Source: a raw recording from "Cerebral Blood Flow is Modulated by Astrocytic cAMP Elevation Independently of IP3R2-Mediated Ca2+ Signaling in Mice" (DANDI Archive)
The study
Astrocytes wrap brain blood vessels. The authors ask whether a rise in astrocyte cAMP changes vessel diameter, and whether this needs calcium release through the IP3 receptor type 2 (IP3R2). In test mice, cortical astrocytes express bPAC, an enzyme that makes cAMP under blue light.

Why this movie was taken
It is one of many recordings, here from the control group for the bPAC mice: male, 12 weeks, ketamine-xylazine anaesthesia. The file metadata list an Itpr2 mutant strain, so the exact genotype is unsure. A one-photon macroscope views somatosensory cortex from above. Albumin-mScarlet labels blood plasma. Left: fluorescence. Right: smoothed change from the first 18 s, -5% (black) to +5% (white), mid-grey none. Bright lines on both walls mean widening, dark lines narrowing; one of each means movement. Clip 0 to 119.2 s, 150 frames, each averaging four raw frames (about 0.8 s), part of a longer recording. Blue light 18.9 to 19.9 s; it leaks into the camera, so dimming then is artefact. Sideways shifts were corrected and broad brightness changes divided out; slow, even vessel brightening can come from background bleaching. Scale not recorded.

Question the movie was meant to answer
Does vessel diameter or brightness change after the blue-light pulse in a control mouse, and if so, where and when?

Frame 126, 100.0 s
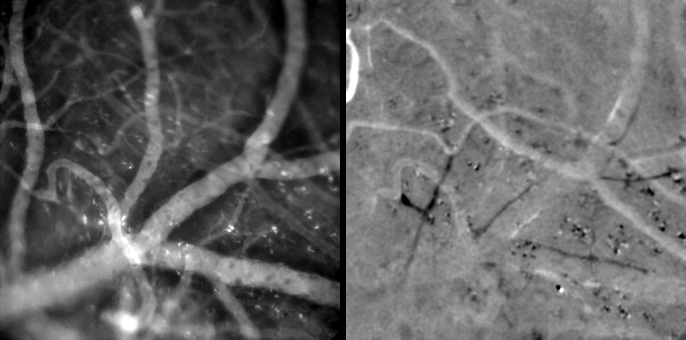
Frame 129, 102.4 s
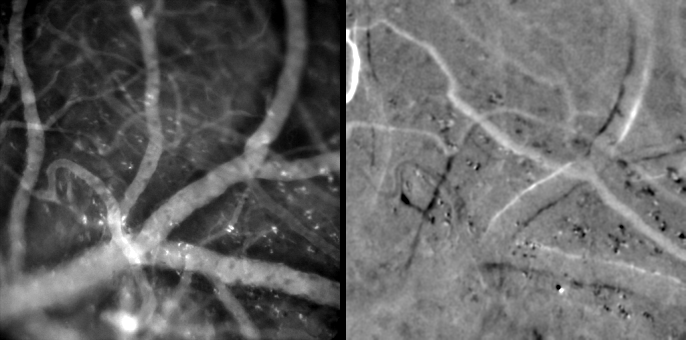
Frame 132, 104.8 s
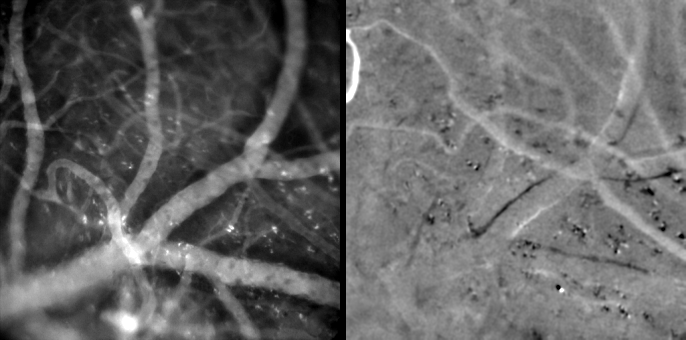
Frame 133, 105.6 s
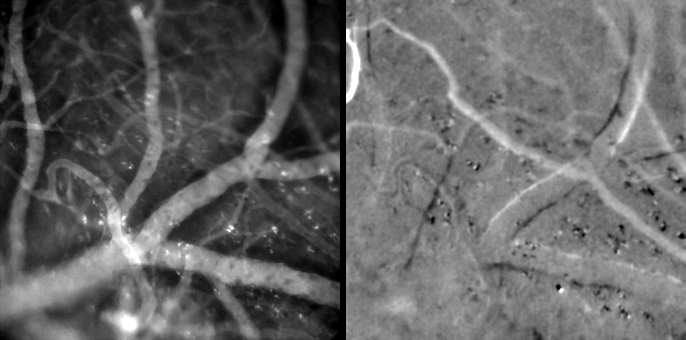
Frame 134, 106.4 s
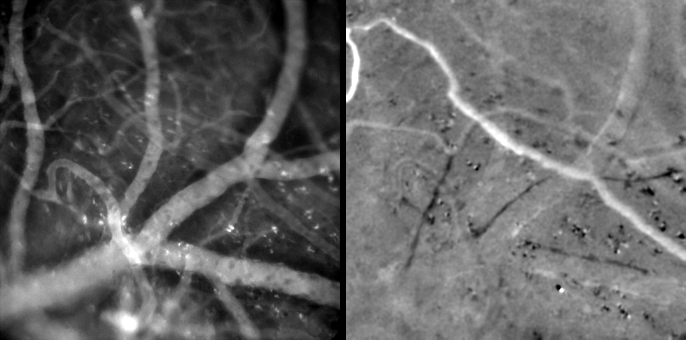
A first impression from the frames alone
One thin vessel steps into a sustained high-plasma state without paired widening lines, about 78 s after the light. Seen: the long vessel is weakly bright from about 36 s, brightens steeply from 98.4 s, reaches about 3% by 106.4 s and stays bright to the end through every vein reversal, including the nearly realigned frame at 119.2 s. The signal is a single central ridge, and the edge vessel is bright with it but dips separately at about 109-113 s. Known: more labelled plasma means either a larger lumen or fewer red cells. Inference: a lower local haematocrit, or a change in upstream red-cell partitioning, fits a ridge with no measured widening. Caution: in a thin vessel blurred by one-photon optics and smoothing, a small dilation could also look like one central ridge. A late light effect cannot be excluded from one recording.

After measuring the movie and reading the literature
One vessel brightens in steps without visibly widening
In one recording of one control mouse, about 78 seconds after a light pulse, a single vessel that moves with the skull-side layer rather than with the cortical veins brightened in two steps while its edges stayed put, which fits blood with fewer red cells, although the red cells themselves were not seen.

What could not be tested comes first: red cells, flow speed, vessel depth and recovery after 119.2 s. The evidence is one event in one vessel, in 1 of 6 recordings, and the stepwise sustained form occurred in 0 of 5 others.

The event itself is secure. From 98.4 s the whole visible vessel brightens, pauses near 1.5%, then reaches about 3% at 106.4 s and stays there. The step is eight times the spread of displaced paths, with no jump in focus or position.

The first reader thought the vessel too thin to separate widening from plasma brightness. Its lower half is in fact resolved, 10 to 11 pixels wide. Half-maximum width did not grow in any of 13 segments. A blur-aware fit favoured brightness over width clearly in 3 of 5 segments, weakly in 1, and was uninformative in 1. The same width measure finds simulated 5% dilation and real dilation in the bPAC movie. In-plane widening is therefore unlikely. A lumen that deepens without widening would look the same from above.

A larger plasma share, meaning fewer red cells, is the best reading, at about 0.7. How it arose is unknown. I considered a changed division of red cells at an upstream junction. Support is thin: the edge vessel's one-frame lead is within its earlier excursions; a 0.4 s lag along the vessel survives motion removal but is below one frame and also appears on some control paths; and of three other thin vessels, one dimmed, one rose and one did not change. An earlier idea, that a side stream entered and filled the lumen lower down, is withdrawn because the brightening is off-centre in both halves. Slowed flow with red cells settling fits almost as well.

The vessel may not lie on the brain. With breathing-like motion it shifts opposite to the cortical veins and with 78 bright dots. If those dots lie in dura or skull, so does the vessel. Related work thins the skull until dural vessels are observable.

Three other movies contain a vessel that brightens without measurable widening, gradually or reversibly; another vessel in one of them widened. One, in 149, steps up near the light pulse, unexplained. Nothing ties the present event to light.

The source paper was not found. The nearest paper opened shows haematocrit redistribution in artificial networks. What may be new is a spontaneous, sustained, two-step change in one living vessel at constant projected width. In practice, a bright ridge in plasma fluorescence should not be called dilation without measuring the walls. Two-photon line scans with depth would decide.

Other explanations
1. Slowing, stasis or red cells sinking, leaving plasma uppermost: 0.2 (a form of red-cell change, counted within the 0.7). For: no widening needed. Against: nothing decisive; speed was not measured.
2. Thickening in depth at constant projected width: 0.15. For: gives the same dome, and a top view cannot exclude it. Against: abrupt steps, including +1.3% in 1.6 s.
3. In-plane dilation: 0.08. For: in the narrow upper segment (20-60) width-only is only slightly worse (rms 18.3 v 15.9) and one lower segment is uninformative. Against: checks.
4. Focus drift or motion: 0.04. For: slow -2% sharpness drift. Against: no jump, displaced-path null, neighbours change in different directions.
5. Background division or bleaching: 0.02; may explain the slow rises in 162 and 199, not steps in one vessel.
6. Light effect: below 0.05; 78 s delay, one recording. 149's step near the light has one instance and is not explained.

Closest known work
Nearest opened: PMC7571285 (passages). In artificial capillary-sized networks, dilating one channel changed haematocrit by up to +19% nearby and -29% elsewhere. Same: uneven redistribution of red cells. Differs: in vitro, imposed cause, no spontaneous step. New here, if the reading holds: a spontaneous, two-step, sustained change in one larger living vessel, at constant projected width.
PMC10487464 (opened in part): same label and thinned-skull macroscopy; measures diameter.
PMC9606131 (passages): introduces the label; no such event in passages read.
PMC4181491 (opened): dural and pial vessels differ in diameter responses in awake mice.
PMC10622421 (passages): red-cell speed varies over time in rat retinal capillaries; mentions temporal haematocrit heterogeneity.
PMC11480766, PMC10767057 (search openings only): red-cell partition in microfluidics.
No closer report found in 10 searches, which is a limited search.

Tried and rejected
WITHDRAWN: a plasma-rich stream entering on one side in the upper course and filling the lumen lower down. The brightening is off-centre in both halves (mostly -0.5 to -4 px above, -0.2 to -2.8 px below; outliers +3.7 to +4.8 and -5.9 to -6.5 where structures cross), so it shows no mixing along the vessel.
WEAKENED: edge vessel leads (5 of 122 earlier frames also exceeded 2%); lag as proof of transport (similar lags in 2 of 5 well-correlated displaced paths after 94 s; the arc vessel showed 0.2 to 0.24 s); reciprocal dimming (1 of 3 traced thin vessels).
Static Gaussian fits hit their bounds and were replaced. Half-maximum outliers (-3.4, -1.35 px) come from adjacent structure, hence medians. Segment 300-330 was not fitted by any width or brightness model. In the lower half the mode regression preferred a dome to the vessel's own profile. Ridge centroid correlated -0.8 with vein motion, possibly leakage from vein walls. The bPAC control path left the vessel over half its length.
PROCESSING: 4-frame averaging blurs step times and makes sub-0.8 s lags interpolated; resizing blurs walls slightly (included in the fit); the right panel's smoothing and 5% limit could round a ridge and clip the edge vessel, but widths were measured in the left panel; division by broad brightness could not brighten one narrow line alone; the one-photon projection hides depth; the excerpt ends at 119.2 s, so recovery is unknown.

